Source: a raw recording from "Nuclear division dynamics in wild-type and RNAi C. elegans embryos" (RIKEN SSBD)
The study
A collection of 3D time-lapse DIC recordings of early C. elegans embryos, either wild type or with one gene silenced by RNAi, made to measure nuclear division dynamics.

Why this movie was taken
It is one recording of many, not chosen for what it shows, and may be uneventful. It shows one embryo after RNAi of baf-1 (B0464.7), one of two baf-1 recordings listed beside four wild-type (N2) ones. Imaging is label-free DIC: there is no fluorescent marker, and grey levels reflect optical relief, not any molecule. The six panels are focal planes of the same embryo, 3.5 µm apart, in reading order, so a nucleus can pass from one panel to the next; material between planes can be missed. Scale 0.158 µm per pixel. Anterior is not marked. There are 179 frames, 40 s apart, from 0 to 118.7 min; time since fertilisation is not recorded and no clock is printed. Each frame was shrunk and divided by its median brightness, so overall brightness cannot be compared over time. 113 frames are missing and black, leaving about 66 usable; events in the gaps cannot be seen.

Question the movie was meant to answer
How do nuclei behave and divide, when and where, in an early embryo after baf-1 RNAi?

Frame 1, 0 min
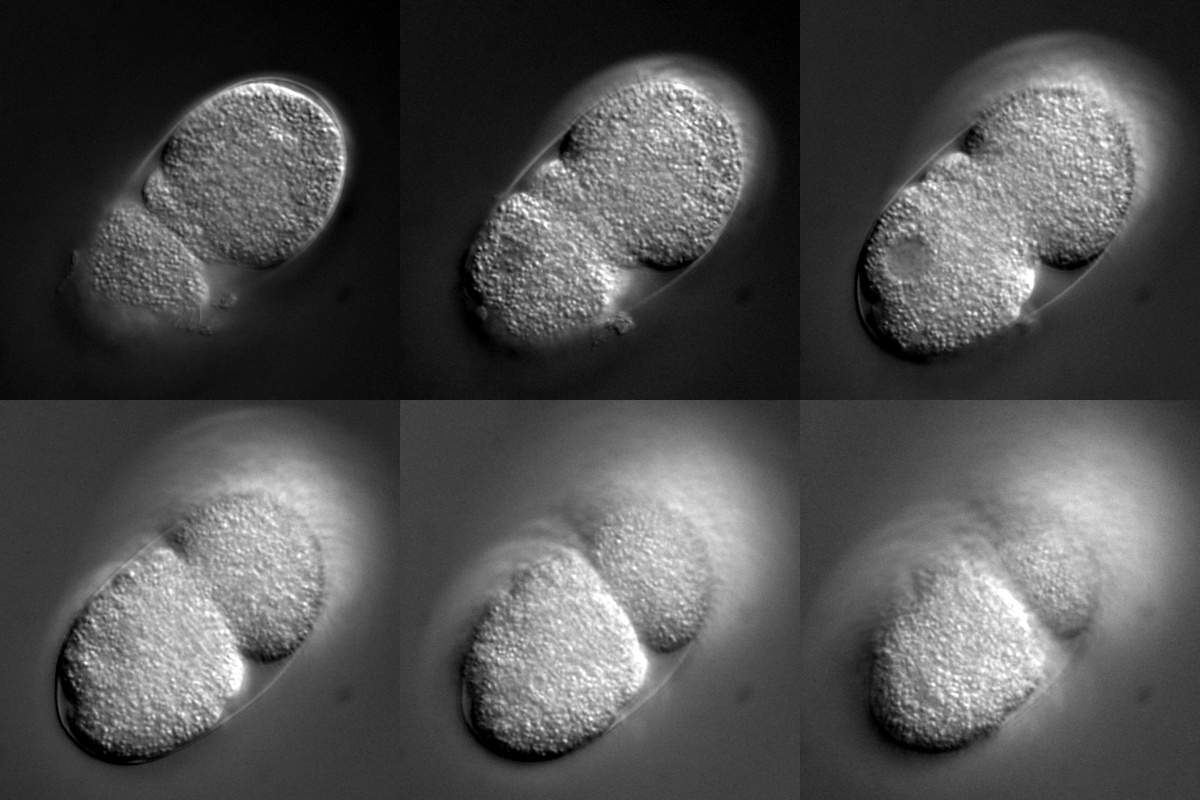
This is an early *C. elegans* embryo inside its eggshell. Normally the egg and sperm pronuclei form, meet and enter mitosis together, and a polarised cortex and off-centre spindle divide the zygote into a larger anterior AB cell and a smaller posterior P1. Nuclear envelopes break down and re-form each cycle. BAF-1, the protein targeted here, binds DNA and links it to lamin and LEM-domain membrane proteins. In other work, its loss causes poor chromosome segregation and misshapen nuclei, so the tests here are whether nuclei re-form round and single, and whether divisions keep time.

Now a deep constriction separates the embryo into two lobes. Yolk-granule-filled cytoplasm appears continuous through the neck in the third plane, while deeper planes show a sharp boundary, so the furrow seems deeper on one side. One smooth, granule-free disc near the outer end of one lobe is probably a nucleus or pronucleus; I see no clear counterpart in the other lobe, though it could lie between planes. The uneven cortex and small bulge beside the neck, with a nucleus near one pole, would fit pseudocleavage, the transient actomyosin furrow before pronuclear meeting. Incomplete first cytokinesis is the alternative, and whether the furrow relaxes should decide. Nothing yet can be assigned to baf-1 loss.

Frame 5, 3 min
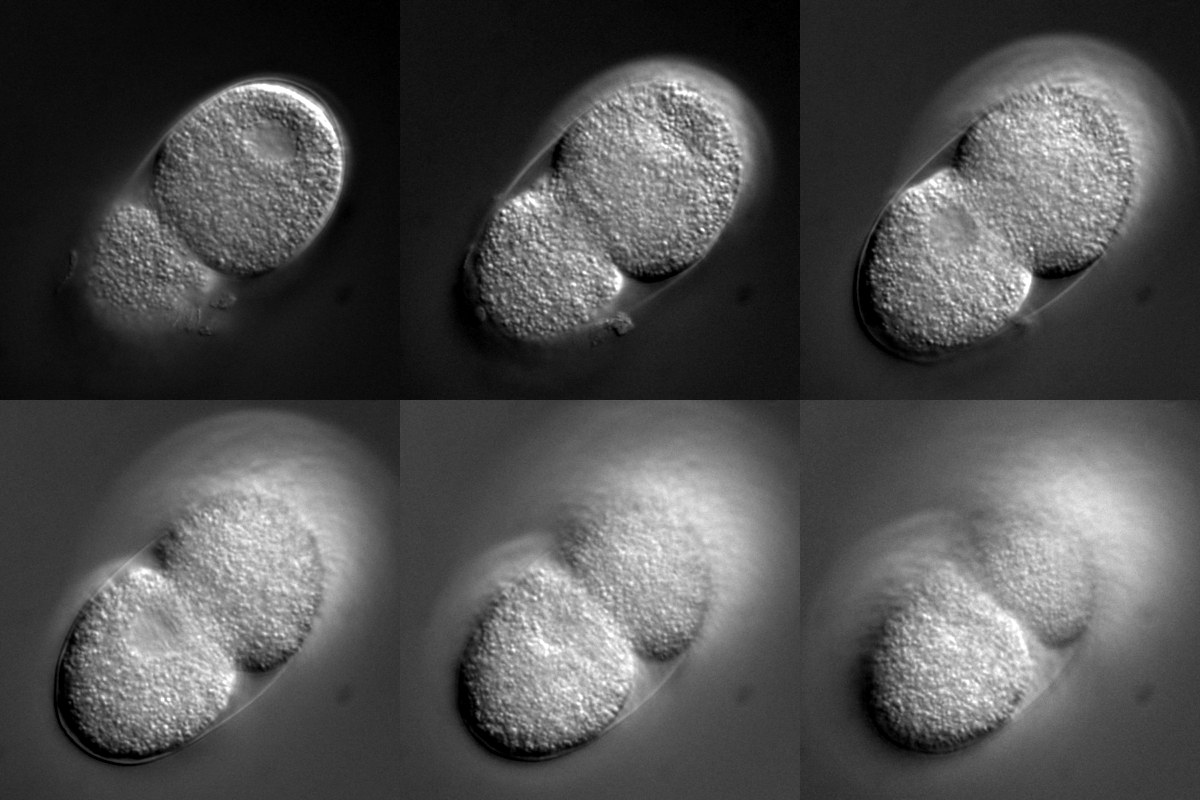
The embryo now shows two nuclei, and one of them is travelling inward. In the lobe where a disc was already visible, the nucleus leaves the outer end by 1 min and approaches the neck by 3 min, covering several micrometres and now spanning the third and fourth planes. In the other lobe, a faint clearing at 1 min becomes a distinct nucleus near the outer end, so the missing counterpart was probably out of plane or too small to resolve.

One mobile and one cortical nucleus fits an egg pronucleus being drawn along sperm-aster microtubules by dynein toward the sperm pronucleus, which would make the mobile nucleus's lobe anterior. The bulge by the neck has gone by 1 min, consistent with cortical contractility calming. The furrow persists, however, so newly re-formed daughter nuclei, one of them centring after first division, remain possible. Passage of the nucleus through the neck would settle it. Neither nucleus is visibly fragmented.

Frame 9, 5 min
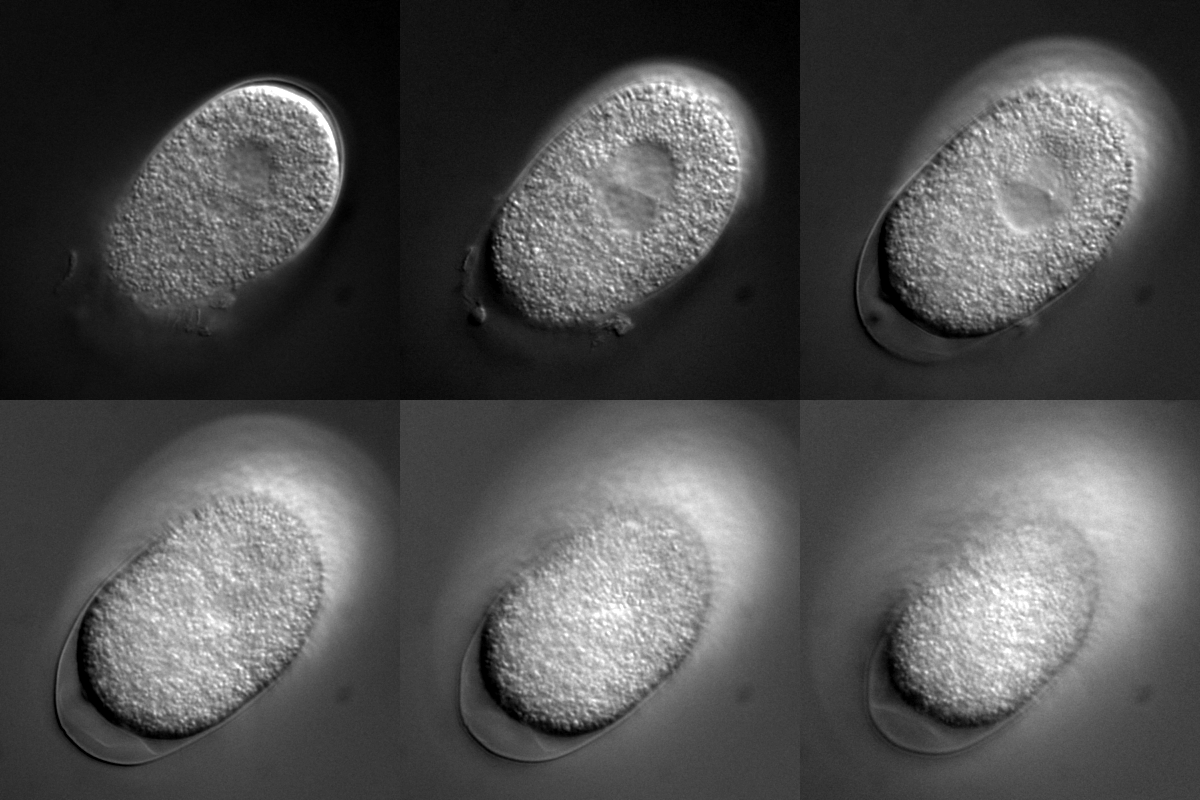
The embryo is now clearly a single-celled zygote whose two pronuclei have met. The furrow has relaxed completely and both lobes have merged into one smooth ellipsoid, so this was pseudocleavage, and the alternatives of incomplete cytokinesis or daughter nuclei can be dropped.

The mobile pronucleus crossed the former neck, covering roughly 11 µm in 2.7 minutes, while its partner moved a shorter way inward and deeper. They now lie pressed together in the second and third planes, nearer the partner's pole. This asymmetry fits dynein hauling the egg pronucleus along microtubules from the sperm centrosomes, making the meeting side probably posterior. The cytoplasm has drawn back from the shell at the presumed anterior pole, probably as cortical tension relaxed and fluid from the furrow was displaced there.

Both pronuclei look single and smooth. In embryos strongly depleted of BAF-1, every egg and sperm pronucleus was multi-lobed (PMC10668030), so BAF-1 is probably only partly depleted here, although fine lobes could escape DIC. Centring and rotation of the pair should follow.

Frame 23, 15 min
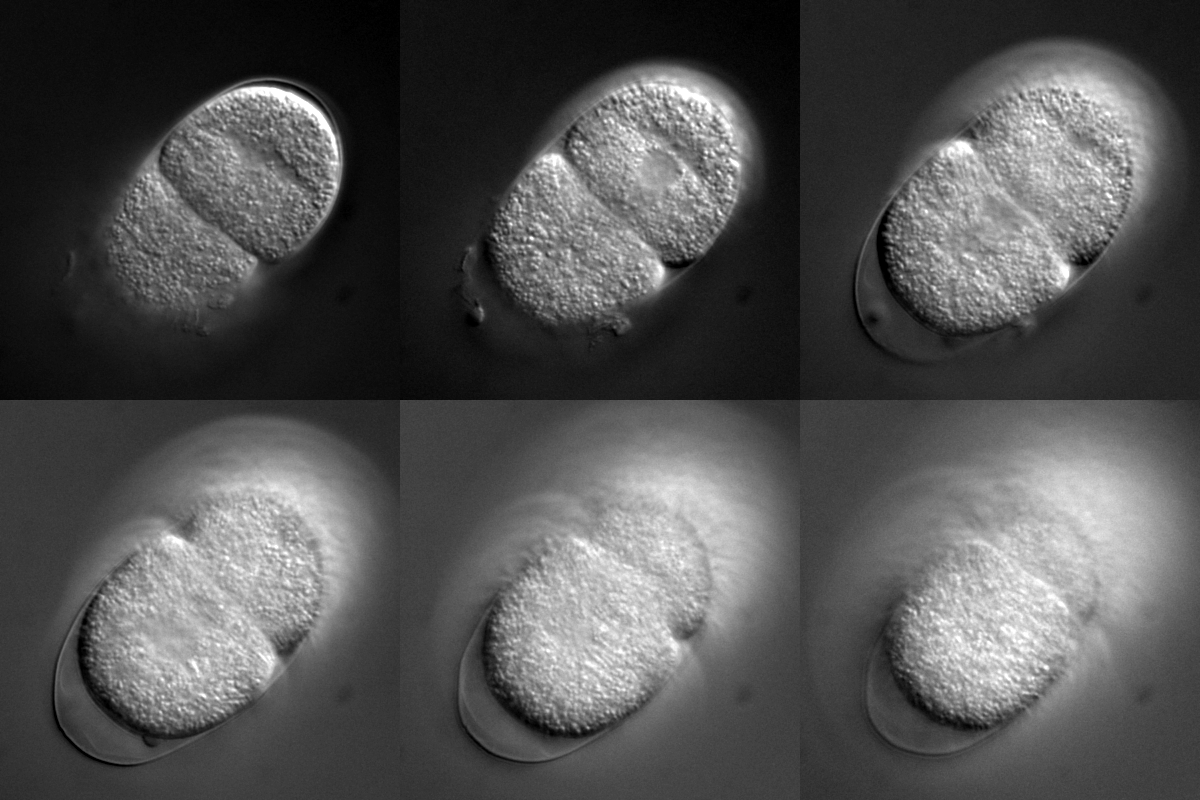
The zygote has completed its first mitosis and divided in two. By 7 min the paired pronuclei had moved toward the cell centre, still smooth. By 9 min both outlines had dissolved, so their envelopes broke down in between, leaving a hazy granule-poor area where the spindle should lie. By 13 min an actomyosin furrow had cut the upper planes, and by 15 min a boundary runs through most planes.

The presumed posterior cell, P1, shows a flattened clear band toward its pole, already present at 11 min, fitting the disc-shaped posterior centrosome that cortical pulling produces in wild type. This supports the polarity assigned earlier; the embryo is tilted, so cell sizes in single planes cannot confirm it.

Nuclear re-formation is at different stages in the planes seen. P1 has a fairly round, clear nucleus by 15 min, whereas AB shows two ill-defined patches, one pressed against the new boundary. Wild-type AB cells in the same dataset also form their nucleus right beside the new boundary, with a pale area, probably the centrosome, deeper in the cell. The AB picture is therefore most simply a young nucleus between planes; chromatin lagging after BAF-1 loss stays possible, and rounding up will help distinguish them.

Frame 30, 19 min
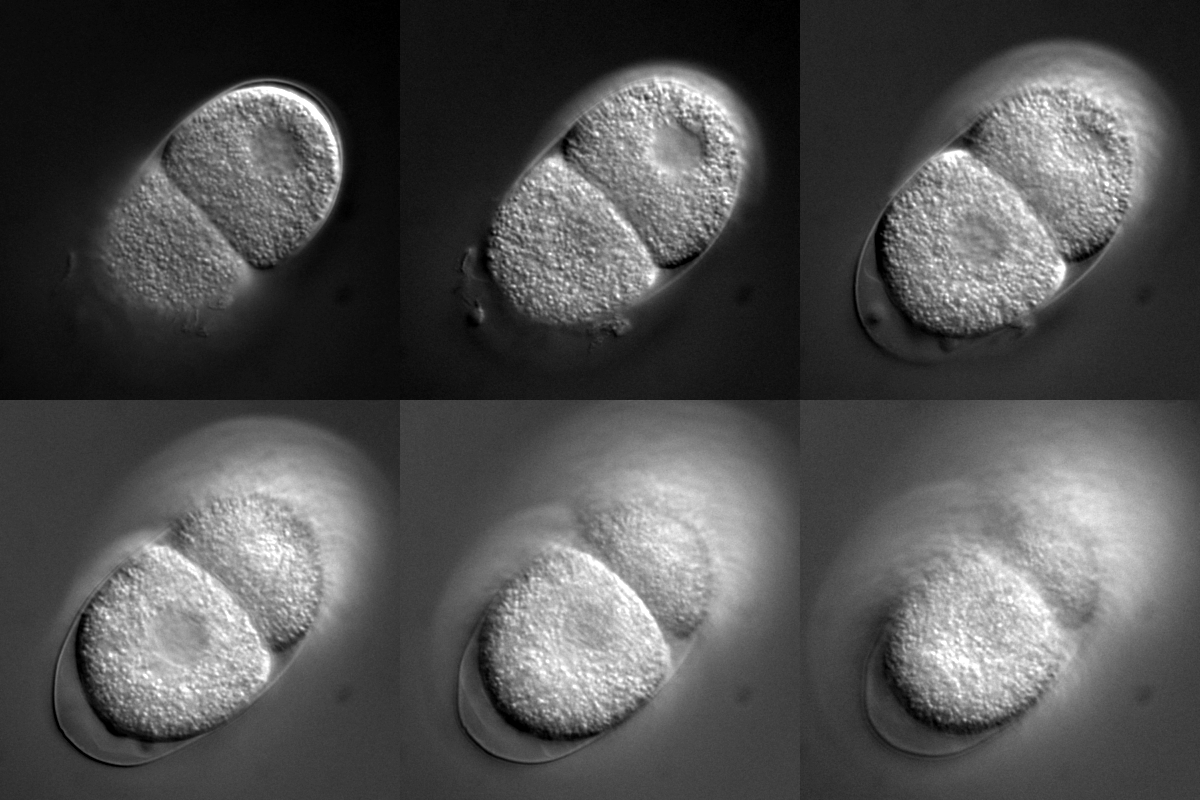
Both daughter cells have entered interphase, each with one main nucleus that is growing and moving away from the new boundary. P1's nucleus enlarges from 15 to 19 min and shifts toward the posterior pole, where the flattened clear band is no longer seen. AB's clear patch still lies near the boundary at 16 min, but by 19 min a rounded nucleus sits near the cell centre, aligned through planes three to five. Growth probably reflects import through re-formed nuclear pores, and the outward movement probably reflects dynein pulling nuclei toward their centrosomes.

AB's earlier patches were therefore probably a young, poorly resolved nucleus, which weakens the reading of scattered chromatin. AB's nuclear edge still looks softer than P1's, though its depth could explain that. Gross nuclear re-formation has worked despite baf-1 RNAi; thin chromatin bridges or small micronuclei would escape DIC.

The boundary has also straightened and its notched edges have closed up, as expected once cytokinesis finishes and the cells press together.

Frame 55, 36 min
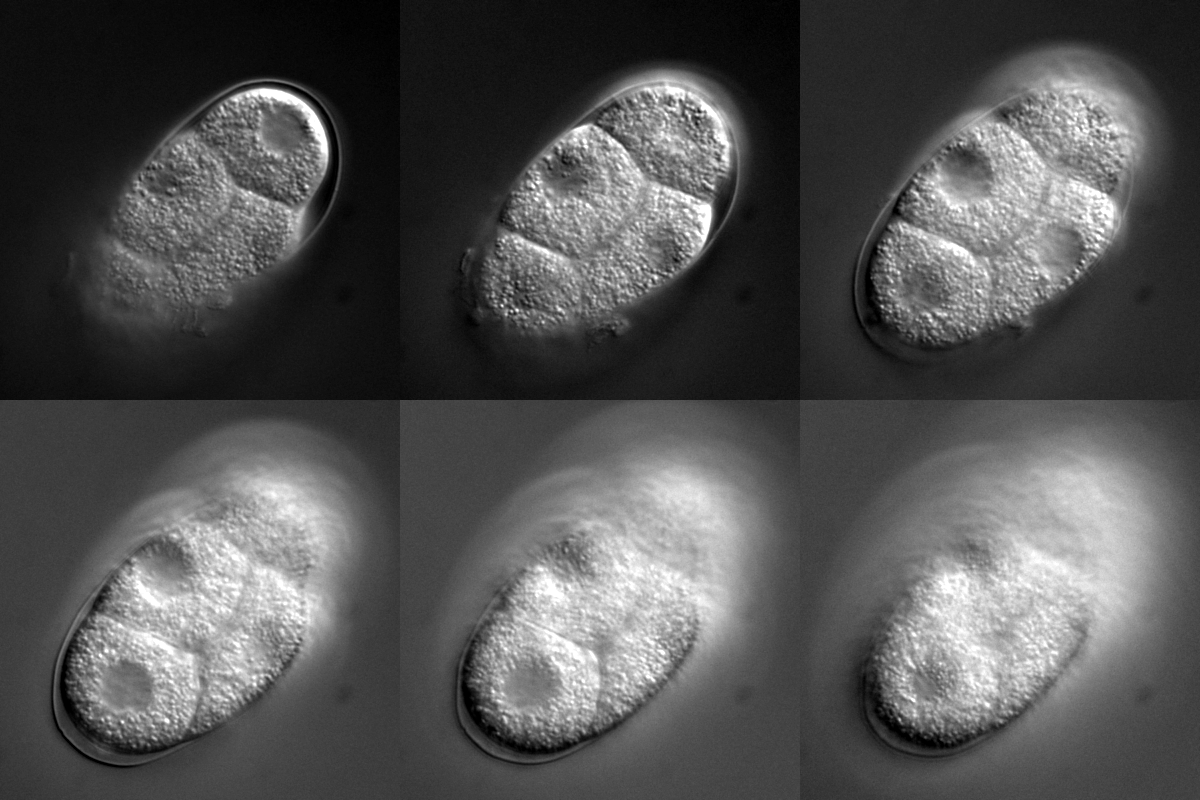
Both cells have completed the second round of division, giving a four-cell embryo in the diamond arrangement normal for *C. elegans*. At 25 min P1 still holds a large, sharply round nucleus, while AB shows only a smaller, ill-defined clearing. AB was therefore probably entering mitosis first, as in wild type, where checkpoint and cell-cycle regulators delay P1. This supports the assigned polarity, although the divisions themselves fall in the gap.

By 36 min ABa lies at the anterior pole and P2 at the posterior, with ABp and EMS between them; I cannot tell those two apart. The diamond probably arises as the confining shell makes elongating AB and P1 slide past each other. The anterior space has shrunk too, as the cells repack.

Each cell has one main rounded nucleus, without obvious fragments. Envelopes have thus re-formed through a second cycle, so baf-1 RNAi may be weak or its defects too fine for DIC.

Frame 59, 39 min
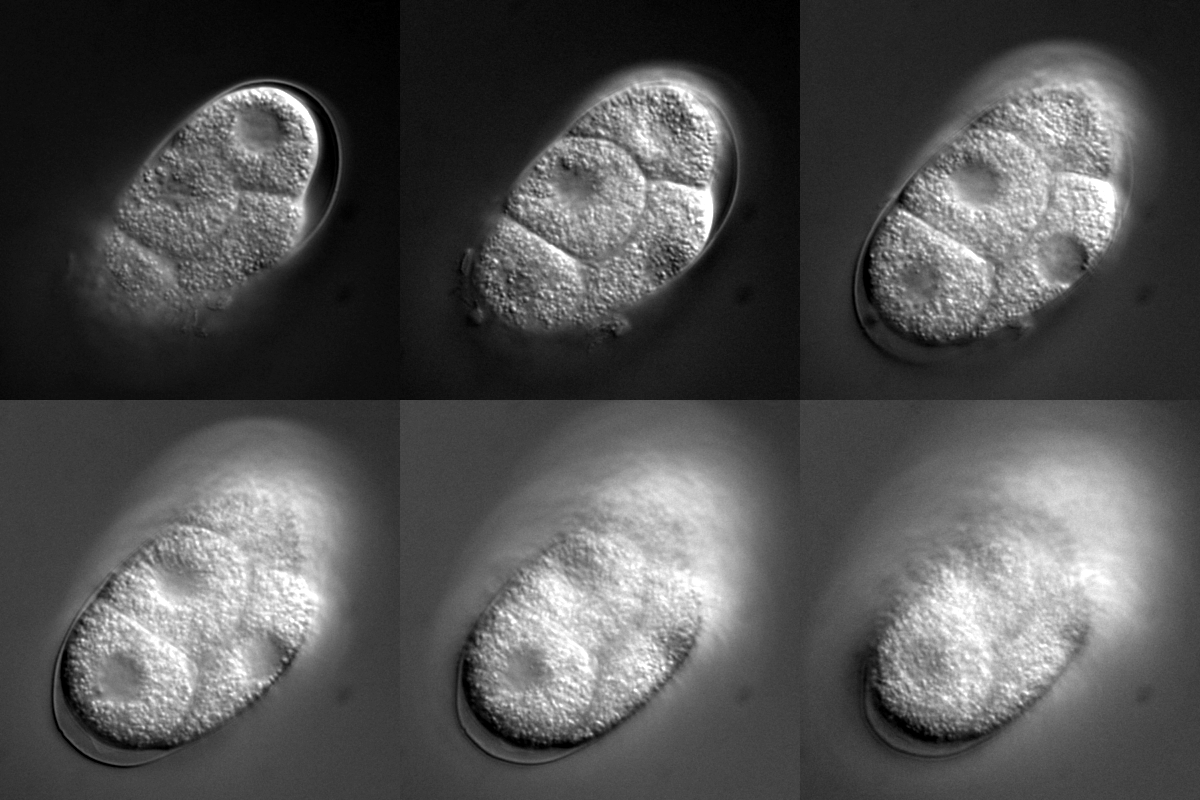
The four-cell embryo is still in the interval between divisions, but two cells appear to be preparing for mitosis. The central cell has rounded up: its contact with P2, angular at 36 min, is now a smooth dome pushing into P2, and its nucleus sits further from the cell's outer surface. The fourth cell curves around it, with a sharply outlined nucleus close to its own outer cortex. ABa's nucleus, crisp in the fourth and fifth planes before, is now softer-edged, though a small shift in depth could also do this.

In wild type, ABa and ABp enter mitosis together, before EMS and then P2. Rounding through rising cortical tension, together with ABa's softening nucleus, therefore tentatively makes the central cell ABp and the crescent-shaped one EMS; which cells lose their nuclei first will test this. P2's nucleus remains round and distinct in the first plane, fitting its later division.

All four main nuclei persist without visible fragments, so this interval adds no clear baf-1 defect.

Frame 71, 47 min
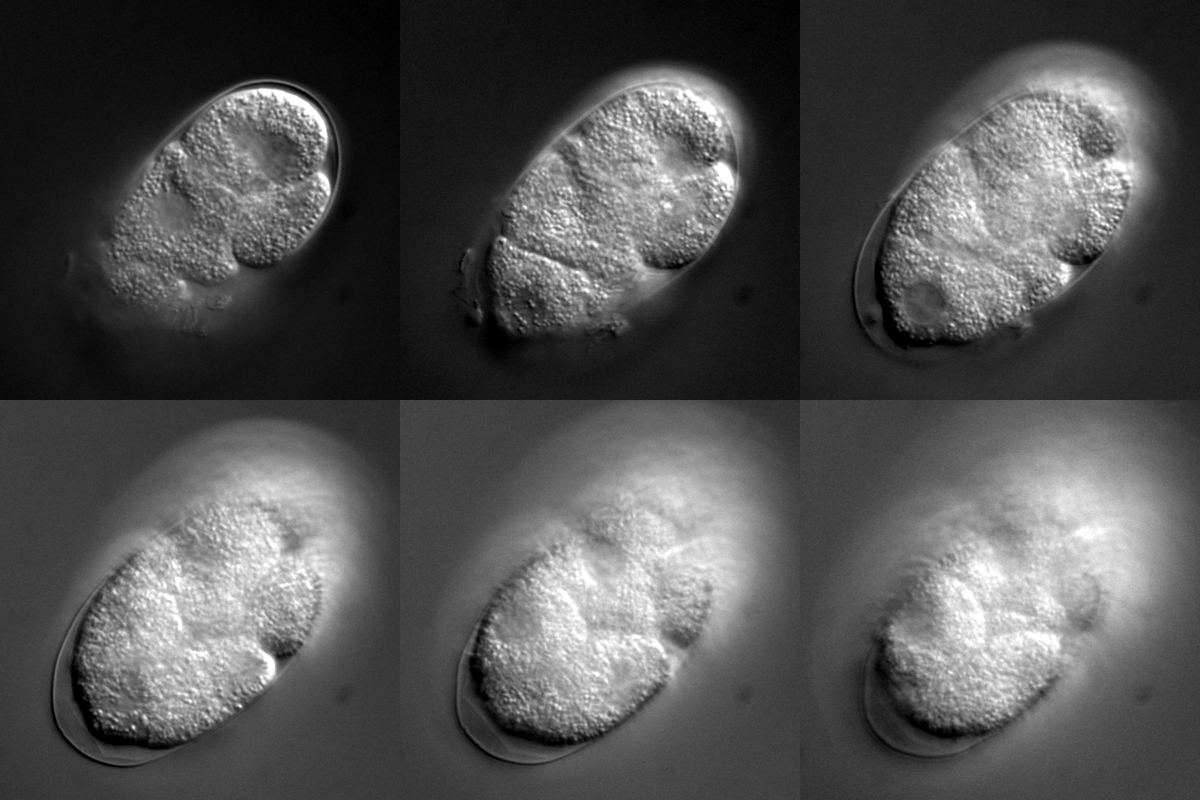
The AB lineage has probably completed its next division and EMS is dividing or has just divided, taking the embryo to six or seven cells, though mitosis itself fell in the gap. The large dome-shaped central cell has been replaced by smaller, newly bounded cells. Rounded clear areas now lie beneath its former surface in the shallowest plane and again in deep planes, fitting daughters separated largely in depth. ABa's territory likewise shows a distinct nucleus near the anterior pole. This supports the tentative ABp and ABa assignments.

The presumed EMS territory no longer has its sharp nucleus. A deep cleft now cuts into its outer surface about where that nucleus lay, separating two rounded lobes from the third plane downward. The place and timing fit EMS cytokinesis into MS, toward ABa, and E, toward P2, which in wild type follows the ABa and ABp divisions; neighbours pulling apart is a less likely alternative. P2 is not visibly cleaved, but its nucleus is now a broader, softer clearing, probably approaching mitosis.

The order AB daughters, EMS, then P2 therefore seems preserved after baf-1 RNAi. The clearest new nucleus is round and single; the others are too indistinct to judge for segregation or envelope defects.

